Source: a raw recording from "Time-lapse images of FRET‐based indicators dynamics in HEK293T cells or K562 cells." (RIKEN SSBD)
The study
Clustered protocadherins are cell-surface adhesion proteins involved in neuronal self-recognition. Two separately transfected populations of live human HEK293T cells were mixed and imaged 24 h later. One expresses mouse protocadherin γB2 with the FRET donor mTurquoise2 in extracellular domain EC1; the other expresses γB2 with the acceptor Venus in EC5. Both lack the intracellular domain and carry the original (pre-optimization) linkers.

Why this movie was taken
It is one of a set of close-ups of donor-acceptor cell contacts comparing original with optimized linkers and matched with mismatched protocadherins. Top, cyan: donor (405 nm excitation). Bottom, yellow: acceptor excited directly at 515 nm, not a FRET channel. Both show the same 27.6 x 7.2 µm field. One confocal plane, 60x; 60 frames about 1.05 s apart, 0 to 61.9 s. Between frames 10 (9.4 s) and 11 (10.5 s) a full-power 515 nm pulse was aimed at an undrawn circle 2.8 µm wide, about 78% from the left and 42% from the top of each panel, to bleach Venus. Lightly smoothed, enlarged 3x (0.046 µm per pixel); fixed contrast per channel, no drift or fading correction; the brightest acceptor pixels saturate.

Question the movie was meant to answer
Does donor brightness in the targeted spot change after the pulse, as a test of FRET between the two cells' proteins?

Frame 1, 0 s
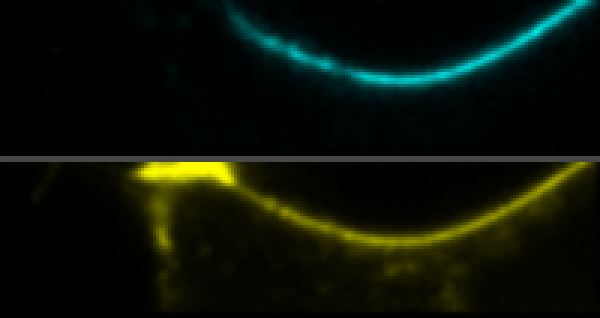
Two HEK293T cells are held together by protocadherin γB2, and their shared contact runs through the field as one curved seam. In structural work on clustered protocadherins, matching molecules from opposing cells bind head to tail through EC1-EC4, so EC1 of one meets EC4 of the other. Cis pairing on each membrane, involving EC5-EC6, can extend these bonds into a zipper-like lattice. That geometry should bring mTurquoise2 on EC1 close to Venus on the partner's EC5, perhaps within the roughly 10 nm that FRET needs. Venus would then drain energy from the donor, and bleaching Venus should brighten it.

The contact is already established: donor and Venus follow the same curve, as expected for γB2 concentrated by trans binding. The donor cell probably bulges from above, while the Venus cell lies below, where faint Venus haze and patches suggest protein inside the cell or on out-of-focus membrane. Donor is patchier along the left arm. At that end, a saturated Venus patch has almost no donor, so it may be a contact between two Venus cells or folded membrane. The target lies on the smooth right arm, still unbleached. Overlap at this resolution shows shared location, not FRET.

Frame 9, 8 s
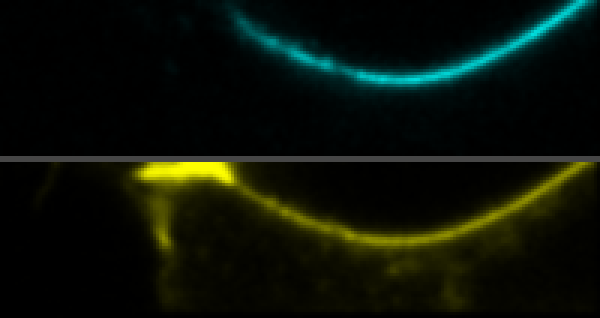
The γB2 contact holds steady through this pre-pulse baseline. Donor and Venus keep the same curve and nearly the same brightness along the right arm, with no sustained change at the target, so neither cell is visibly advancing, retracting or peeling away. Both proteins lack their intracellular domain, so this stability does not depend on that tail. Extracellular γB2 bonds probably help hold the membranes together, though HEK293T cells' own adhesion proteins may contribute.

A steady seam does not mean its molecules are fixed: labelled γB2 could diffuse or exchange along it without changing the total signal. Only a bleached gap would expose that movement. The left arm's donor patchiness persists, with small fluctuations in its spots. Venus patches beneath the seam also vary slightly, perhaps from vesicle movement or focus, but not clearly beyond frame-to-frame noise. Any FRET is still hidden within this baseline donor level.

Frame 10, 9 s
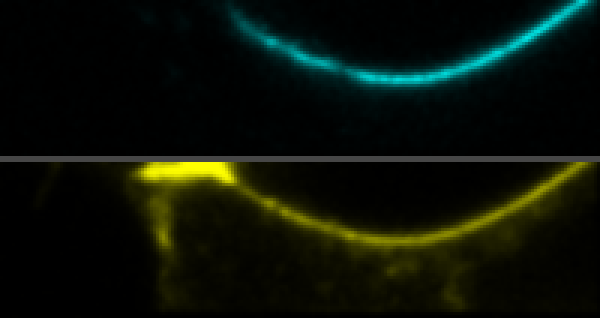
The γB2 contact is unchanged over this last second before the pulse. Neither cell shifts its membrane, and donor on the target arm stays within about 1% of its baseline level, with Venus within a few percent. This makes the frame a fair reference. The donor here is already at whatever brightness any energy transfer to Venus leaves it, so a local rise after Venus is destroyed would be the sign of FRET.

On the left arm, the donor beads flicker in brightness but keep their places. The outermost one sits on a Venus bead, as it has in the preceding frames, so both partners are probably gathered in a small cluster or membrane fold there. The Venus patches and strand beneath the seam change no more than between any earlier pair of frames. Nothing at the target is shifting on its own before the pulse.

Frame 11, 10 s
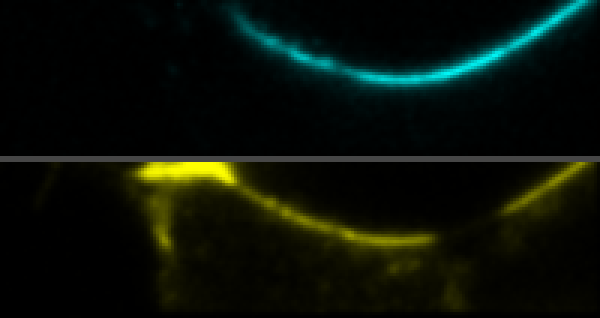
The pulse has destroyed about 90% of the Venus fluorescence on the target arm, and mTurquoise2 on the facing cell is at once about 20% brighter there. The Venus gap is nearly dark for about 2.9 µm and about 3.5 µm wide at half depth along the membrane, yet the donor line runs unbroken through it, so the membranes have not visibly separated: the γB2 is presumably still in place, carrying a dark fluorophore. With its acceptor lost, EC1-mTurquoise2 would emit light it previously passed to Venus on EC5. The donor rises by only a few percent along the rest of the seam, as FRET between the two cells' proteins predicts. That also makes a focus shift unlikely.

One frame is still thin evidence. Bleached Venus can form a cyan-emitting product, and bright yellow-exciting light alone can brighten CFP and Cerulean by 10-15% (PMC3072413).

The gap's edges grade over about 1 µm, and the outer flank has lost about a quarter of its Venus over roughly another 2 µm, so stray light bleached beyond the circle. Venus haze inside the cell below the spot has dimmed too. Later frames must show which of these pools refills.

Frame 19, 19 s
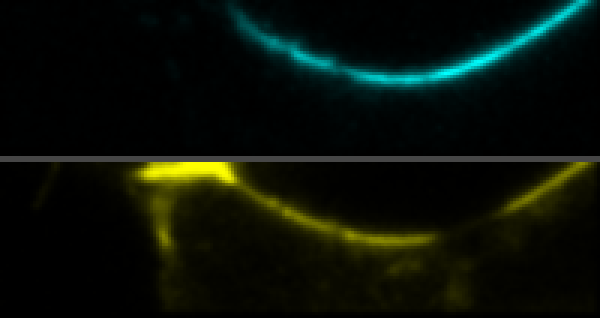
Bleached Venus γB2 stays trapped at the contact, and the mTurquoise2 facing it stays about 20% above baseline. Nine seconds on, the Venus gap is still open. Its edges have softened slightly and its middle holds only about 14% of the unbleached seam's level, so little fluorescent γB2 has crept in from the flanks. LI-cadherin, whose tail is not anchored to the cytoskeleton, moves at about 0.12 µm²/s within HEK293 contacts and refills within minutes (PMC3478510); at 0.1 µm²/s this gap's middle should already hold about a quarter. Trans bonds, probably reinforced by a cis lattice, would explain the slower exchange. Losing the intracellular domain may even help: γB4 without it forms an ordered zigzag array between HEK293 cells, which the full-length protein does not (PMC11830823).

The donor gain lasts as long as its acceptor is missing, as FRET predicts. Donor at the neighbouring bottom of the curve, where Venus survives, is essentially unchanged. This argues against a momentary flicker or a uniform focus shift. Venus converted into a cyan-emitting form, or donor brightened by the pulse itself, would also stay in place, so those alternatives survive.

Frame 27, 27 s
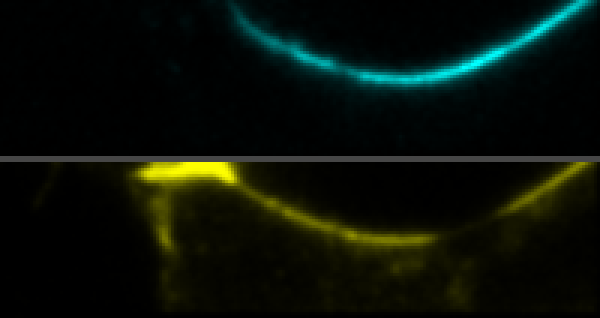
Bleached Venus γB2 is still held at the contact about 17 s after the pulse, and its mTurquoise2 partners remain bright. The Venus gap keeps nearly the same edges and a very dim middle, with no clear filling beyond the slight softening seen earlier. Freely diffusing protein at 0.1 µm²/s could by now have crossed the gap's half-width of roughly 1.5 µm, so the case for trapping, probably by trans bonds and a cis lattice, is stronger.

The donor's brightest stretch stays opposite the gap, although its peak flickers along the arm. This still fits lost FRET, but does not show that donor γB2 is immobile: any newcomer there would also face dark Venus and stay unquenched.

Venus inside the cell behaves differently. The faint haze beneath the target, dimmed to about 73% by the pulse, has climbed back to about 82% relative to haze farther away. This internal or out-of-focus pool is evidently mobile, yet it has not visibly resupplied the contact with fluorescent γB2.

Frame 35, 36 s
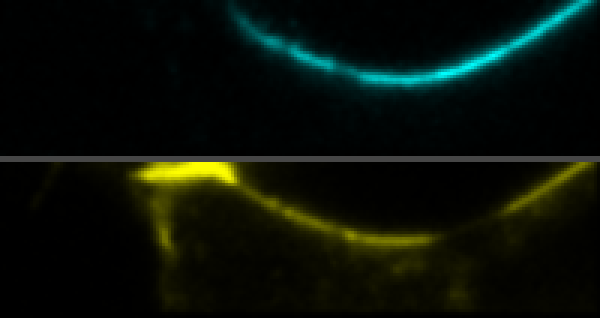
About 26 s after the pulse, γB2 at the contact still shows almost no exchange. Venus on the target arm stays nearly dark between much the same borders, and mTurquoise2 opposite remains the brightest donor along the seam. Diffusion at 0.02 µm²/s should have raised the gap's middle to about 17% of the flanks by now, but it is near 10%; the slight softening of the borders fits roughly 0.002 µm²/s, some fifty times slower than the 0.1 µm²/s benchmark. One caution is that the contact is a sheet seen edge-on. The pulse probably also bleached γB2 above and below this plane, leaving the sides as the main source of fresh protein, so slow refilling need not mean that every molecule is locked in the lattice.

The donor on the target arm holds a plateau about 21% above baseline. It is a few percent lower in this frame than at 27 s, but neighbouring frames straddle the same level, so this is ordinary flicker and FRET has not resumed. The membranes keep their shared curve, so adhesion holds.

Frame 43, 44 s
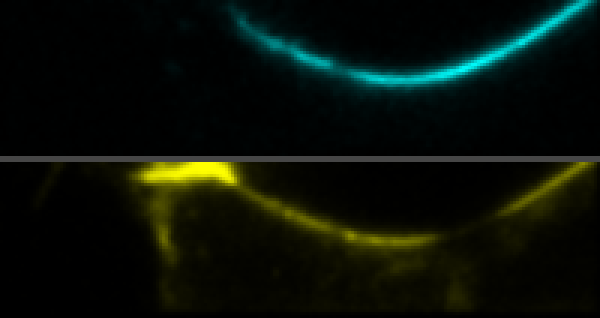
Bleached Venus γB2 remains held at the contact about 34 s after the pulse, and the mTurquoise2 facing it has stayed bright. The gap in the Venus seam keeps its width and a nearly dark middle; its borders are a little softer, but no fluorescent γB2 has clearly moved to the centre. Slow exchange of trans-bonded, probably cis-linked molecules still explains this best.

The donor on the target arm flickers without declining, about 23% above baseline, while the bottom of the curve, where Venus survives, is only about 3% up. The boundary of the donor gain therefore still follows the loss of Venus.

Venus along the unbleached seam has dimmed by about 17% since the start, while the donor has not, as expected for Venus fading under repeated excitation. At the far end of the contact, the upper part of the bright Venus patch has thinned by about 30%, yet its lower edge keeps its brightness, so fading alone does not explain it; a shifting fold, a remodelling contact or a small focus change could. The shared curve holds, so the cells remain attached.

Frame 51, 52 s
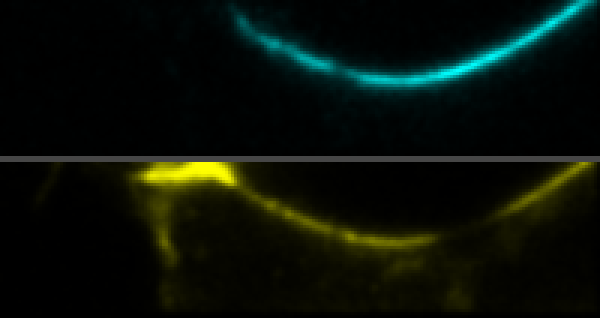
ΓB2 at the contact remains almost locked in place about 42 s after the pulse, and the cells stay attached along the same curve. Venus on the target arm is still nearly dark between similar borders. If Venus γB2 diffused from the flanks at 0.02 µm²/s, roughly a quarter of the signal should have returned to the gap's middle by now, but only about a tenth is there, so effective mobility is probably lower still.

The unbleached seam gives a hint of the same stability: a small Venus bead just left of the curve's bottom, and a dim donor notch beside it, hold their positions. The notch has deepened from about 61% to 55% of neighbouring donor, and Venus next to the bead has thinned too. A membrane fold or a local shortage of both proteins fits this better than stronger quenching, which would dim only the donor.

mTurquoise2 is still brightest facing the gap. The gain's persistence fits continued loss of acceptor, but cannot by itself exclude Venus converted into a cyan-emitting form or donor brightened by the pulse.

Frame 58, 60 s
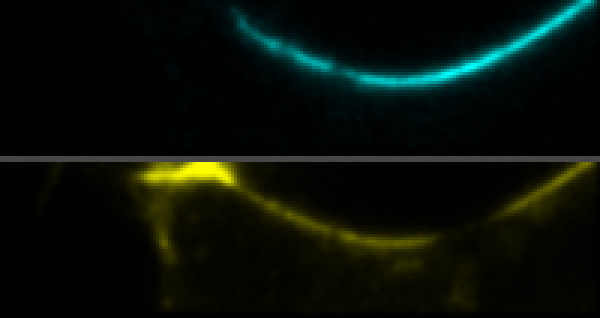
ΓB2 at the contact has barely exchanged by about 50 s after the pulse, and the two cells remain joined along the same curve. The Venus gap keeps its dark middle and similar borders. Diffusion from the flanks at 0.02 µm²/s should have restored the middle to roughly a quarter by now, against about a tenth seen, which again points to lower mobility, probably from trans bonds reinforced by cis contacts.

mTurquoise2 facing the gap stays about 24% above baseline, with flicker. Its local gain appeared with the loss of Venus and has lasted while Venus stayed dark. That supports FRET between the two cells' proteins, but does not prove it: a mismatched pair, and bleached Venus-only and donor-only membranes, would test for bleaching artefacts.

The donor notch left of the bottom persists, and the Venus bead beside it keeps its contrast. Venus is now starting to dim everywhere together, on the seam, the strands and the intracellular haze, while the donor does not. So broad a drop within seconds in one channel points to Venus excitation or detection rather than γB2 leaving the contact.

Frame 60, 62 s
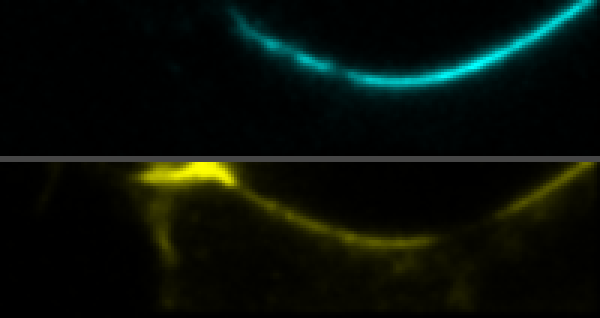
The γB2 contact shows no real change in the final two seconds. Venus on the target arm is still dark about 51 s after the pulse, mTurquoise2 opposite stays bright within its usual flicker, and the cells share the same curve. Venus keeps dimming throughout the field, by about 16% over five seconds, with no loss of donor, so this is not the contact coming apart.

For the question the movie was meant to answer, donor brightness at the target did change: it rose about 22% as some 90% of Venus was lost, and stayed raised. The simplest reading is that EC1-mTurquoise2 on one cell had been passing energy to EC5-Venus on the other across bonded γB2, even with the original linkers, at an average efficiency near 18%. Cyan-emitting Venus is probably a minor part: haze bleached just off the seam raised the donor signal only about an eighth as much per Venus lost. Direct brightening of mTurquoise2 by the pulse is not excluded.

The lasting gap shows that fluorescent Venus γB2 is replaced very slowly, but not whether individual trans bonds ever open; molecules could unbind and rebind locally. Judging these linkers requires the optimized and mismatched pairs.

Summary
Two HEK293T cells are joined along a curved contact where protocadherin γB2 collects. In structural work, matching γB2 molecules bind head to tail through EC1-EC4 and also pair in cis near the membrane (PMC5106212), which can link these bonds into a lattice. This could bring EC1-mTurquoise2 on one cell within FRET range of EC5-Venus on the other.

From 0 to 9.4 s, both labels follow the same steady curve. By 10.5 s, the pulse has removed about 90% of Venus fluorescence from a gap 2.9 µm wide at its dark core and 3.5 µm at half depth, while the facing mTurquoise2 is about 20% brighter and unbroken. γB2 is presumably still there, with its Venus dark. The gap stays open to 62 s; its borders soften slightly but its middle stays nearly dark. The donor keeps its gain, with flicker. The unbleached Venus seam fades about 20% by 52 s, probably from imaging; from about 57 s all Venus dims together while the donor does not, probably a change in Venus excitation or detection. The membranes keep their curve to within about 0.1 µm, so the cells stay attached without γB2's intracellular domain.

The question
Yes: donor brightness at the target rises about 22% after the pulse and stays there to the end, while the rest of the seam changes by at most a few percent. Along the seam, the gain scales with the Venus lost. This favours loss of FRET between the cells' γB2 molecules, with an apparent efficiency near 18%.

The movie shows the brightness change clearly, but answers the FRET test only partly. Cyan-emitting bleached Venus looks minor: in two other contacts with these linkers, Venus bleached where donor was scarce barely raised the donor signal. Intense yellow-exciting light can also brighten cyan proteins directly, 10-15% for CFP and Cerulean (PMC3072413). Those two contacts gained only about 9% and 13% with similar Venus loss, so such an artefact probably explains less than half of this gain. Two contacts with optimized linkers gained about 50%, a small comparison that fits better energy transfer. Mismatched γB2 pairs and a bleached donor-only contact are still needed.

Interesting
1. Venus γB2 barely refills the gap in 51 s: its middle rises from about 11% to 16% of the unbleached seam, while the intracellular or out-of-focus haze below regains over 40% of its loss. The profile fits about 0.002 µm²/s, against 0.12 for LI-cadherin in HEK293 contacts (PMC3478510). Trans bonds and a cis lattice may hold it, as tailless γB4 forms ordered arrays (PMC11830823). I am confident that refilling is slow, less so of the cause, since the pulse probably bleached above and below this plane. Test by FRAP of cis-interface mutants, and of γB2 on contact-free membrane.

2. The donor notch left of the curve's bottom deepens from about 61% to 53% of its neighbours, and Venus beside it thins as well. A membrane fold or local shortage of both proteins fits better than stronger FRET; the notch is fairly certain, its cause is not. Bleaching Venus there, with donor lifetime imaging, would separate quenching from shortage.

3. The saturated Venus patch at the left end has almost no donor, and the upper side of its left part thins by about a third by 52 s while its lower edge holds, so fading is not the whole cause. It may be a Venus-Venus contact being remodelled; confidence is low, since focus or a slight shift could contribute. Z-stacks with a membrane dye and lower gain would test this.

